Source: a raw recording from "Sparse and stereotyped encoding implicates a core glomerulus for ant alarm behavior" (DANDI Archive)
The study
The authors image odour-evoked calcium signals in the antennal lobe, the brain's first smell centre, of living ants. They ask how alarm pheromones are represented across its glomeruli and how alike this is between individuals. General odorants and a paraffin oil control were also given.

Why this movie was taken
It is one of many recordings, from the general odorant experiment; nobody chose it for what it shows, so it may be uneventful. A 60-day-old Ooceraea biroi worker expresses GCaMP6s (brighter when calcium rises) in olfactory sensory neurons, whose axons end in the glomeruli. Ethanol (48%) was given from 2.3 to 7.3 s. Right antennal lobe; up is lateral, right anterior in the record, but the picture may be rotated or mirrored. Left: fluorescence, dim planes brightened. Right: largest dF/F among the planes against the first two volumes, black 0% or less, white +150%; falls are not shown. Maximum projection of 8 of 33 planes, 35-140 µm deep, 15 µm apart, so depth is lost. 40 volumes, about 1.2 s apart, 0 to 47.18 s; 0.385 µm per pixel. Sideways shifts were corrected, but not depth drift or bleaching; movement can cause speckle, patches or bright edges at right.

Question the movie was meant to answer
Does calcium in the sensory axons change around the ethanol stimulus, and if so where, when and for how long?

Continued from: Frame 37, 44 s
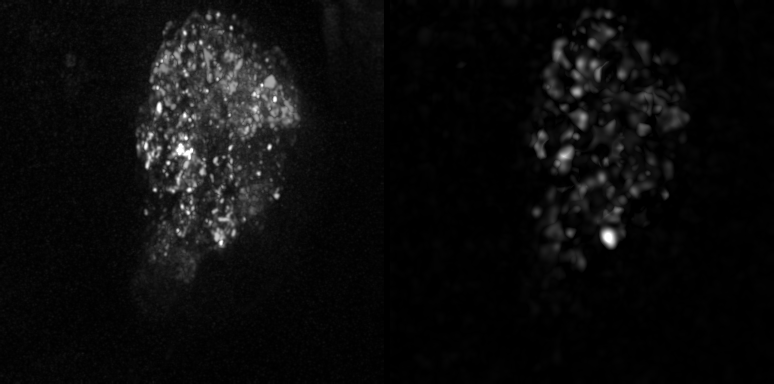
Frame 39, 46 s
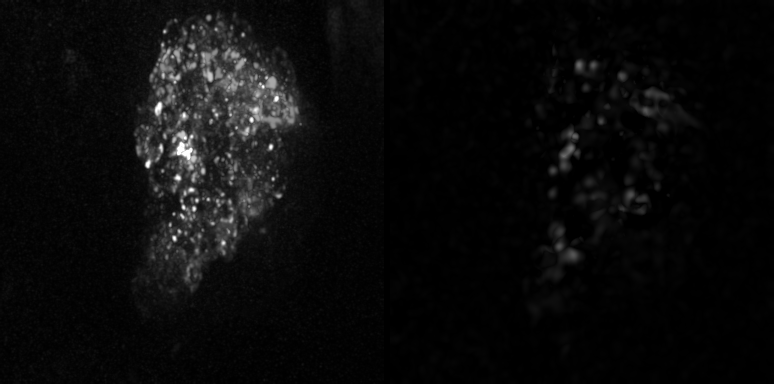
The antennal lobe stays displaced through 45 s, then drops back close to its starting depth within one volume, about 39 s after ethanol ended. The sequence is a hold followed by an abrupt return, so the slow muscle relaxation I suggested at 44 s looks less likely than a contraction that was sustained and then released.

The spot at the edge near the narrow end stays near the top of the scale through 45 s, then vanishes along with its bright terminals as the narrow-end ring and small mid-lobe ring reappear. GCaMP6s would not normally lose so large a calcium signal in about a second, so displaced terminals explain it better than local firing.

At or near the candidate glomerulus, a faint broken arc is visible, much like the 38 s remainder and far weaker than during the pulse. It could be slight calcium fluctuation, but a chain of spots beside the mid-lobe cluster and a soft patch in the broad end suggest incomplete realignment instead.

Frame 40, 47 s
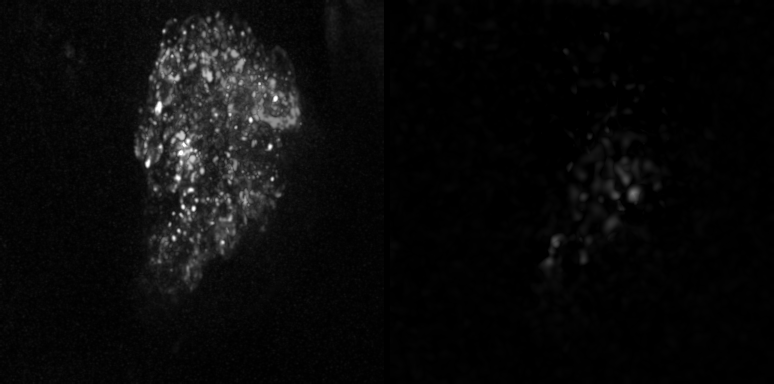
The antennal lobe is still making a smaller depth adjustment as the recording ends, about 40 s after ethanol stopped. The small mid-lobe ring and the narrow-end ring lose definition in resting-type fluorescence, while the chain of spots beside the mid-lobe cluster and the soft patch in the broad end vanish together. A faint mesh replaces them across the middle, as slightly displaced terminals would produce.

At or near the candidate glomerulus, the broken arc becomes a compact, moderate spot. Spontaneous firing is possible, but its change of shape during a depth shift makes a bright terminal moving into view more likely. Such late rises weaken shape and brightness alone as evidence of an odour response. The opposite-edge glomerulus stays dark.

Overall, the movie supports one probable response, at that opposite-edge glomerulus: its terminals brighten by 5 s, stay raised through the pulse and fade over the following 5 s or so. The brighter candidate may also have responded, but movement explains much of its rise. No widespread response can be separated from movement, and smaller ones could remain hidden.

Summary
Olfactory sensory neurons carry odour signals from the antenna to the antennal lobe. In insects generally, neurons sharing a receptor converge on one glomerulus, where calcium entering their terminals supports transmitter release; GCaMP6s reports this input. Before ethanol, the terminals sat near baseline. By 5 s, about 3 s into the pulse, two glomerulus-sized sites brightened on opposite edges of the lobe. The weaker, a soft oval patch, was strongest near the end of the pulse at about +50%, halved by 10 s and was almost gone by 18 s. The stronger, C-shaped and partway toward the narrow end, faded by 13-15 s but brightened again by 18 s, together with a fine process outside the lobe that had also appeared at 5 s. The lobe then moved repeatedly, mainly in depth, near 24-25, 28, 36, 40 and 42-45 s. Apparent rises spread widely but mostly vanished when the earlier pattern of terminals returned, so displaced bright rims explain them better than firing.

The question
Partly. One small glomerulus at the lobe's edge probably responded: its sensory terminals brightened between 4 and 5 s, stayed raised to 7-8 s and decayed over about the next 5 s. It kept fading as drift returned at 16-18 s and was dark when the lobe was near its starting depth later, so movement explains it poorly. In another ethanol trial from the same ant, a patch at the matching place rises and decays at nearly the same times. The brighter C-shaped site is uncertain: it followed depth even before ethanol, brightened again with the drifting process, returned at 30 s and has no clear counterpart in that second trial. Some calcium may be mixed in, since it was brighter during the pulse than later movement alone reproduced. Displaced volumes show no separable response. Without a paraffin oil trial, ethanol cannot be separated from the air stream or solvent as the cause; small responses and decreases would be missed.

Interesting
First, the weaker patch is the more convincing response. I am fairly confident that it is calcium, less so that the patch is a single glomerulus, since it has a dim outer part beside a brighter neighbour. Full-depth imaging with movement correction, with repeated ethanol and paraffin oil trials, would test this.

Second, the lobe repeatedly visits similar displaced positions: 24-25 s resembles 42 s, and the mid-lobe arc and its curl recur at 28, 40 and 42 s. I am confident of the recurrence, less so of the cause. Muscle contraction or haemolymph surges could drive it; faster imaging alongside video of the antennae, mouthparts and abdomen would test this.

Third, a fine branched process outside the lobe is clear at 5-8 s and again at 18 s but barely visible at 0, 40 and 47 s. Its segments come and go as if it were crossing the imaged planes, so it serves as a partial marker of drift. It may be a stray sensory axon or an autofluorescent trachea; its identity is a guess. Antibody staining for GCaMP and imaging ants without the indicator would distinguish these.

